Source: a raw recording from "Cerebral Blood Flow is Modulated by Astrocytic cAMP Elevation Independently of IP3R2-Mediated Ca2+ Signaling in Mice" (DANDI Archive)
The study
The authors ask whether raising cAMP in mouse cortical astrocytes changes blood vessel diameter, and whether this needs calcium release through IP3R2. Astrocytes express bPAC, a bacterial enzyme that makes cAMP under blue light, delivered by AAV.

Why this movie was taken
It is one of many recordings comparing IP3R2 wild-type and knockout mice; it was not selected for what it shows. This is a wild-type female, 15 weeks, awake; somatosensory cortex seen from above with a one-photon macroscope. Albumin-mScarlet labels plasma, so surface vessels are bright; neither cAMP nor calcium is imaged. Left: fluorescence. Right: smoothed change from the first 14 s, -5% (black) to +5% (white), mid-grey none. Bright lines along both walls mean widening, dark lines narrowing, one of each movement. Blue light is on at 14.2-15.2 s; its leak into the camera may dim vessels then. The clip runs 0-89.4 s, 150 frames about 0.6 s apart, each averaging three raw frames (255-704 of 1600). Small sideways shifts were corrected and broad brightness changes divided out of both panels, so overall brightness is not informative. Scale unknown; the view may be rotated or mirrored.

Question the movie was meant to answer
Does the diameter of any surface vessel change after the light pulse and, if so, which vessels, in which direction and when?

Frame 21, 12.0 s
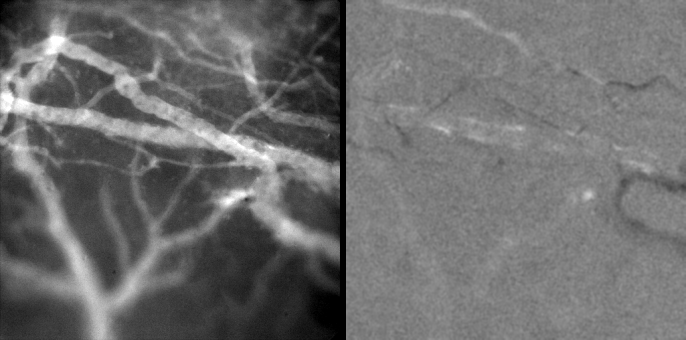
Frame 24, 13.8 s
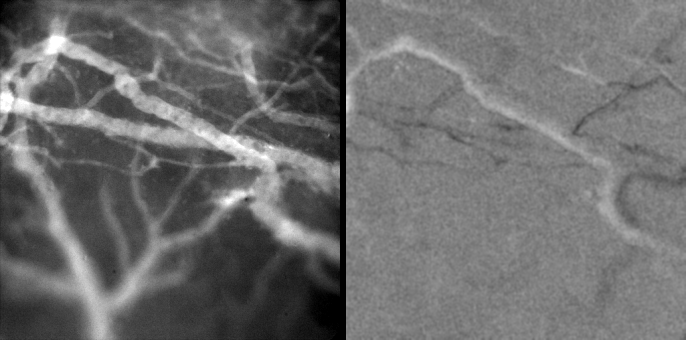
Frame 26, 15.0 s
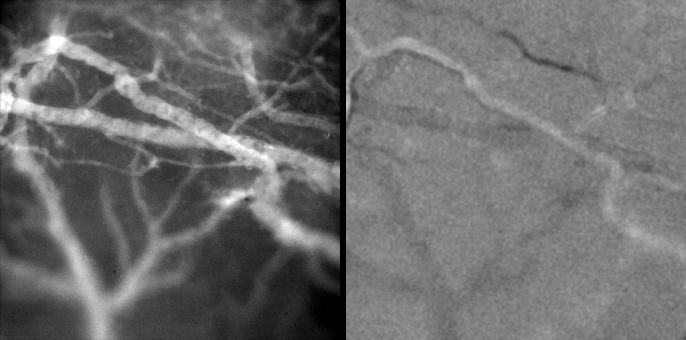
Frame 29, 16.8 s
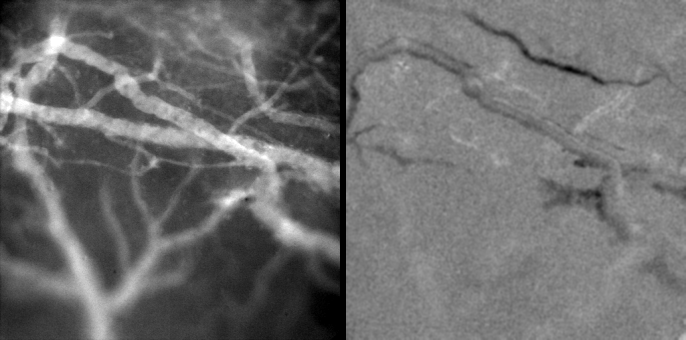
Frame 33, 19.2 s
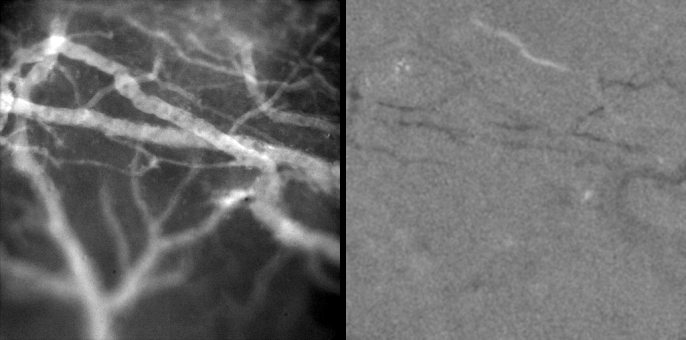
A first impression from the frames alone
After the light, the network shows its dilation-associated pattern but the artery hardly widens. At 16.8-17.4 s the upper thin vessel is as dark as it gets, the diagonal trunk is darker than average and the venous tip is dark. The same three changes accompanied the pre-light dilation at 10.2-10.8 s, when the artery widened about 6-7%. After the light it reaches only about 2%. The venous tip also darkens around other suspected movements (9.6, 71.4 and 83.4 s), so the mouse may have startled at the flash. The missing dilation could mean that the artery was still refractory after the 11 s event, that the movement was small, or, speculatively, that astrocytic cAMP opposed the dilation.

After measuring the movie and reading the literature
After a flash, vessels react; artery barely widens
In one trial, surface brain vessels of an awake mouse showed after a blue flash the dimming that usually goes with arterial widening, yet the main artery widened only 1-2%, possibly because a small movement fell into the after-swing of a widening about 3 s earlier.

This rests on one light event in one movie; no behavioural trace, opsin-free control or repeat was available, so the cause is untested.

The pattern itself is real. At 16.2-17.4 s the thin upper vessel and venous tip are nearly at their darkest of the movie and the diagonal trunk reaches its darkest. Three no-light events look similar, at 10.2, 72 and 83.4 s, with arterial trunk peaks of 6.9, 4.1 and 8.9%; after the flash it is 1.5%. Sideways drift is at most 0.1 pixel, and the pattern peaks after the light leak, although a slight focus change may add to the tip.

Two things make the mismatch less striking. Fine branches did widen by 3-7%, about half or less of the earlier event, and relative to them the trunk's shortfall is about one standard deviation. That branch rise is itself within spontaneous range (22% of no-light times). And the flash fell 3-4 s after a dilation peaked, when the trunk was 1.9% below baseline, the diagonal trunk bright and the thin vessel starting to darken again. Similar after-swings occur without light: diagonal brightening follows 6 of 8 other trunk peaks, thin re-darkening 6 of 8, both together 4 of 8. The undershoot is absent after the 58.8 s peak, so the sequence is not fixed. Subtracting the two clearest after-swings removes the early thin darkening but leaves most of that at 16.2-17.4 s. A brief new movement is the simplest inference for this remainder; whether the flash caused it is not shown.

The other movies do not settle the matter. Arteries rise after the light by 4-15% in four of five and hardly at all in the same mouse's other field, but none of the six movies exceeds its own spontaneous rises at the 5% level. They neither establish a flash response nor strongly exclude a cAMP effect.

Known work makes the elements ordinary. The nearest paper opened, PMC10487464, found blue light dilating arterioles about 18% in opsin-free awake mice and ascribed it to startle. Dural constriction with pial dilation in locomotion is reported in PMC4181491, and a draining-vein drop not scaled with movement size in PMC11931294. That the thin vessel here is dural is inferred.

The best explanation is a small movement within an after-swing (0.6), next ordinary loose scaling between vessels (0.22); cAMP opposing dilation gets 0.04. The source paper could not be read. What remains is one example and a caution: a spontaneous dilation seconds before a light pulse can make the evoked response look small.

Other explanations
1. Ordinary variation: dural/venous dimming and arterial dilation are only loosely scaled (thin-artery correlation peaks at -0.41, tip -0.51), needing no after-swing. About 0.22. For: trunk-versus-branch residual is 1 SD. Against: smallest of 4 composite events.
2. True arterial refractoriness. For: f105 and f128, 3.5-4 s after dilations, carry thin darkening without trunk widening. Against: they also show a bright diagonal and weaker tip sign, so may be rebound without new drive. About 0.07.
3. Astrocytic cAMP opposes dilation. For: the sole light event has the smallest trunk response. Against: n=1; rec_16130419 and knockout 416 show walls brightening after light in the change panel, though not beyond chance by the rise test, so this counter-evidence is weak. About 0.04.
4. Axial shift or light leak as the whole cause. For: f25-26 dimmed by leak; lower-right sharpness dips. Against: pattern peaks at f28-30, after the pulse. About 0.07.

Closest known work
Nearest, PMC10487464 (passages opened): same kind of thinned-skull, albumin-mScarlet awake imaging; a 3 s blue LED dilated arterioles 17.9% in opsin-free controls and 14.5% in Astro-Optoalpha1AR mice, ascribed to seeing the light and startle, direct light effect not excluded. Differs: Gq, group means, no vessel-by-vessel mismatch in the passages read.
PMC4181491 (opened): in locomotion most dural vessels constrict (-11.2%), pial arteries dilate (19.7%), veins less and more slowly. Differs: no light.
PMC11931294 (passages opened): at locomotion onset meningeal and draining veins lose haemoglobin signal; the draining-vein drop was not scaled by event size.
PMC5290324 (search abstract only): light dilates naive vessels.
PMC4764666: not in the open collection.
Left as new: only a single-trial example of a weak trunk response beside strong thin-vessel and tip signs, timed in an after-swing.

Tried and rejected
Went against the reading: the chance test removed the earlier claim that 4 of 5 other movies show light-evoked dilation; the branch rise is also within spontaneous range; no undershoot follows the 58.8 s peak; rec_16130403 thin-line candidates show no clear post-light dip. Regression predicted a 7.6% trunk peak against 1.5% seen, which supports the mismatch, but it misses left-out blocks by up to about 5 points and was not used as a test. Discarded: thin-vessel edge width (-74% at f29-30, algorithm failure), lower-branch fit at f17, second knockout segment moving opposite to the first, frame-difference movement index during the leak.
Processing: the change-panel reference (first 14 s) includes the 10.8 s dilation, and broad brightness was divided out, so small percentages and slow offsets there are relative; frame averaging (0.6 s) can blunt sub-second peaks but not a 2 s dilation. Widths come from the left panel. Processing is unlikely to create the contrast between events, but axial shift could contribute to the tip.

